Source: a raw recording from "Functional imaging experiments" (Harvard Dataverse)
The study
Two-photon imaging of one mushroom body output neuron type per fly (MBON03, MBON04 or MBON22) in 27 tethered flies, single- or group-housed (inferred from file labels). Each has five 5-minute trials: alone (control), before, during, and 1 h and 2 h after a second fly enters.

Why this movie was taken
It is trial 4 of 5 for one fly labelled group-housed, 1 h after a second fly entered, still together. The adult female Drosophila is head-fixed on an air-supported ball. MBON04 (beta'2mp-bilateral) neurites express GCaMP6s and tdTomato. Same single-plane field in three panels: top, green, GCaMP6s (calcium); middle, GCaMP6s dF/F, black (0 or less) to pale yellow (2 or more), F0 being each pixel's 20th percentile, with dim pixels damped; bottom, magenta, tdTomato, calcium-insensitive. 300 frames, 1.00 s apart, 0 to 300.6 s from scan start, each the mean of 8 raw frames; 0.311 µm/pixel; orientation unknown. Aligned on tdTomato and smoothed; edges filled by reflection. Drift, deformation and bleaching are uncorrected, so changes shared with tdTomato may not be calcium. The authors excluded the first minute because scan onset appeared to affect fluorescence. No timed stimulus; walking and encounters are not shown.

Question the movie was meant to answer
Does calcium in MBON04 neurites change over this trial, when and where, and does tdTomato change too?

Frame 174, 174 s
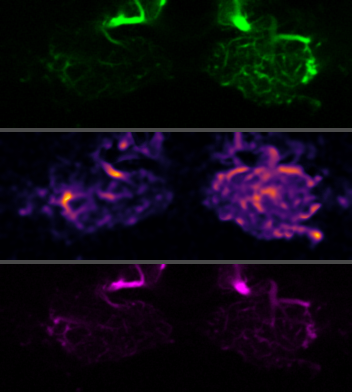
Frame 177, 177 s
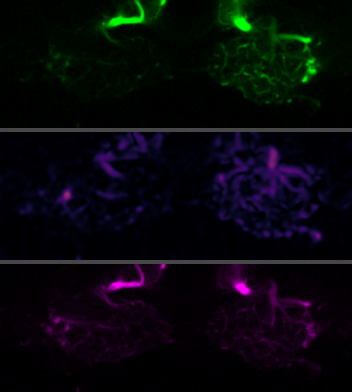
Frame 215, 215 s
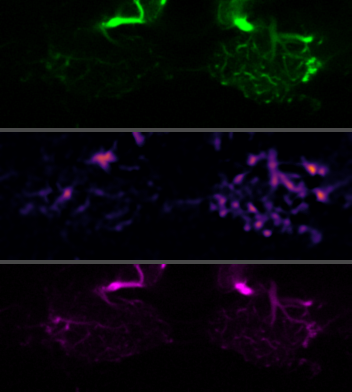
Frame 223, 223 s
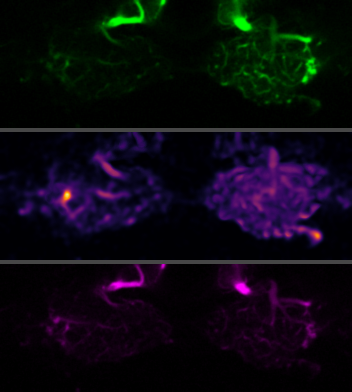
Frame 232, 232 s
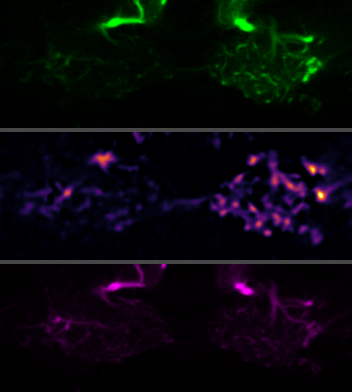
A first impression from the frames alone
Strong two-sided calcium rises cluster in about one minute of a mostly quiet trial. Seen: at 174, 188, 206-214 and 223 s, dF/F spreads through most fine branches of both arbors, while tdTomato changes little at 174 and 223 s. Earlier notes measured GCaMP6s about 20-35% (brighter arbor) and 45-60% (fainter arbor) above position-matched moments at the peaks of the strong rises, with shorter rises at 182 and 202 s. From about 10 to 88 s and 236 to 299 s no comparable rise appears. Inference: MBON04 may enter a temporary active state with repeated bursts lasting several seconds, rather than firing isolated random bursts. A spell of walking, grooming or contact with the other fly, or a change in arousal, could gate it. None of these is shown, so social cause is untested.

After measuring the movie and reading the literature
One-minute cluster of two-sided calcium rises in MBON04
In one fly, a memory-related neuron type brightened repeatedly on both sides for about a minute, and the brightening is very probably calcium rather than brain movement, but what drove it, and whether the other fly mattered, cannot be told from these movies.

The decisive tests, aligning these rises to ball movement and encounters and repeating them in other flies, could not be run. What follows is one fly, five trials, and no known cause.

MBON04 belongs to a glutamatergic output-neuron group whose activation promotes wakefulness. The first reader saw two-sided rises bunched at about 172-230 s. The main doubt was focus, because this brain moves and some of the brightest dF/F frames are shifts of the imaged plane.

I compared each frame with frames of the same tdTomato structure. Focus-shift frames lost their signal, and the rises stayed. In 8 of 8 checked peak frames green rose in both arbors, by 26-70% left and 13-37% right, while tdTomato changed by -11 to +2%. Only 1 of 214 outside frames reached the smallest of these two-sided rises. Match quality was equal inside and outside, and the number of matches made little difference. Both whole arbors rise, while unsaturated trunk pixels hardly change.

Processing is unlikely to have made this. Rigid alignment, 8-frame averaging and smoothing act on both channels, which would make tdTomato change too. Averaging does hide events shorter than a second. The dF/F panel exaggerates focus shifts, and I did not use it to measure the rises. A single plane cannot exclude small depth changes that tdTomato fails to show; tdTomato residuals do correlate with green (0.35 left, 0.70 right), though they are small.

The rises are bunched, but statistically this is moderate. All 16 frames above 0.2 after frame 60 fall in the window. Seven bouts start in it, three come earlier and none later. With the window length taken from the finding, p is 0.0015-0.006. Leaving it free gives 0.008-0.017, or 0.04-0.085 after counting five trials, and event counts lose significance when peaks are merged at 10 s with lower thresholds. The rest of the trial is quieter, not silent.

Position-matched rises also occur in 3 of 4 other trials, and 'alone' has none. 'Before' precedes sight of the second fly, so company is not needed.

I infer a passing behavioural or arousal state, at about 0.55. It starts about 5 s after the trial's largest lurch, and large displacements then pause. But only 2 of 6 lurches were followed by a raised mean, and the displacement-calcium relation reverses in 2h.

The nearest paper I opened is PMC10168698, in which glutamatergic calcium follows walking. I found no report of this MBON04 pattern, but no source paper was available.

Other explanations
1. Random bursts that happen to bunch, no distinct state: about 28%. For: window chosen by eye, one fly, p depends on threshold, merging and window (0.001-0.45), and 0.04-0.085 after counting five trials. Against: 16 of 16 strongest frames fall in the window; fixed-window p 0.0015-0.006.

2. Encounter with the other fly: about 10%. For: it was present. Against: position-matched rises at 221-250 s in 'before', with that fly out of sight. Encounter video not available.

3. Focal or motion artefact: about 5%. For: a huge lurch just before onset; single plane; small depth shifts that tdTomato does not reveal cannot be excluded. Against: matched frames, equal match quality, focus-shift frames cancel, whole-arbor pattern.

4. Bleaching or scan onset: about 2%. For: tdTomato falls over the trial, and matches come from different times, which gives tdTomato -11 to +2% at the peaks. Against: signals return to baseline at 198 and 217; the onset transient is over by about frame 25.

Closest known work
Nearest: PMC10168698 (opened by keyword): brain-wide calcium, including glutamatergic neurons, closely follows spontaneous walking bouts. Same: spontaneous, state-linked rises in a glutamatergic population. Differs: MBON04 is not isolated in the passages read, and no one-minute cluster is described. Left as new: only the example itself, in one fly, without behaviour.

PMC4637407 (opened by keyword): the MBON-gamma5beta'2a/beta'2mp/beta'2mp_bilateral group is wake-promoting, and PAM activation evokes dendritic calcium rises. Differs: evoked, and cell types pooled.

PMC4273436 (opened by keyword): the same group, including MBON-04, promotes wakefulness. No spontaneous imaging in the passages read.

PMC4416108 (opened by keyword): learning roles of beta'2mp and related neurons; no passage on spontaneous activity appeared.

PMC7582864 (opened by keyword): social attraction and the gamma lobe; no match for GCaMP or MBON.

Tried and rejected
- Focus or motion as the sole cause: judged unlikely after matched-frame and ridge corrections.
- A lurch triggers the state: 2 of 6 tdTomato-dip lurches ('before' 207, '1h' 166) are followed by a mean of 0.08 or more; 'alone' 171 and 'during' 142, 186, 233 give -0.03 to +0.02.
- A pause in brain displacements predicts calcium: depends on threshold; reversed in 2h.
- Ridge residuals near 166-170 and 'before' 207 blow up by extrapolation, so matching was preferred.
- tdTomato is not a perfect null: its residuals correlate with green at 0.35 left and 0.70 right in this trial, though they are small (sd about 0.02).
- Thick trunks rising equally: not seen in unsaturated pixels.
- Behaviour movie: not openable.

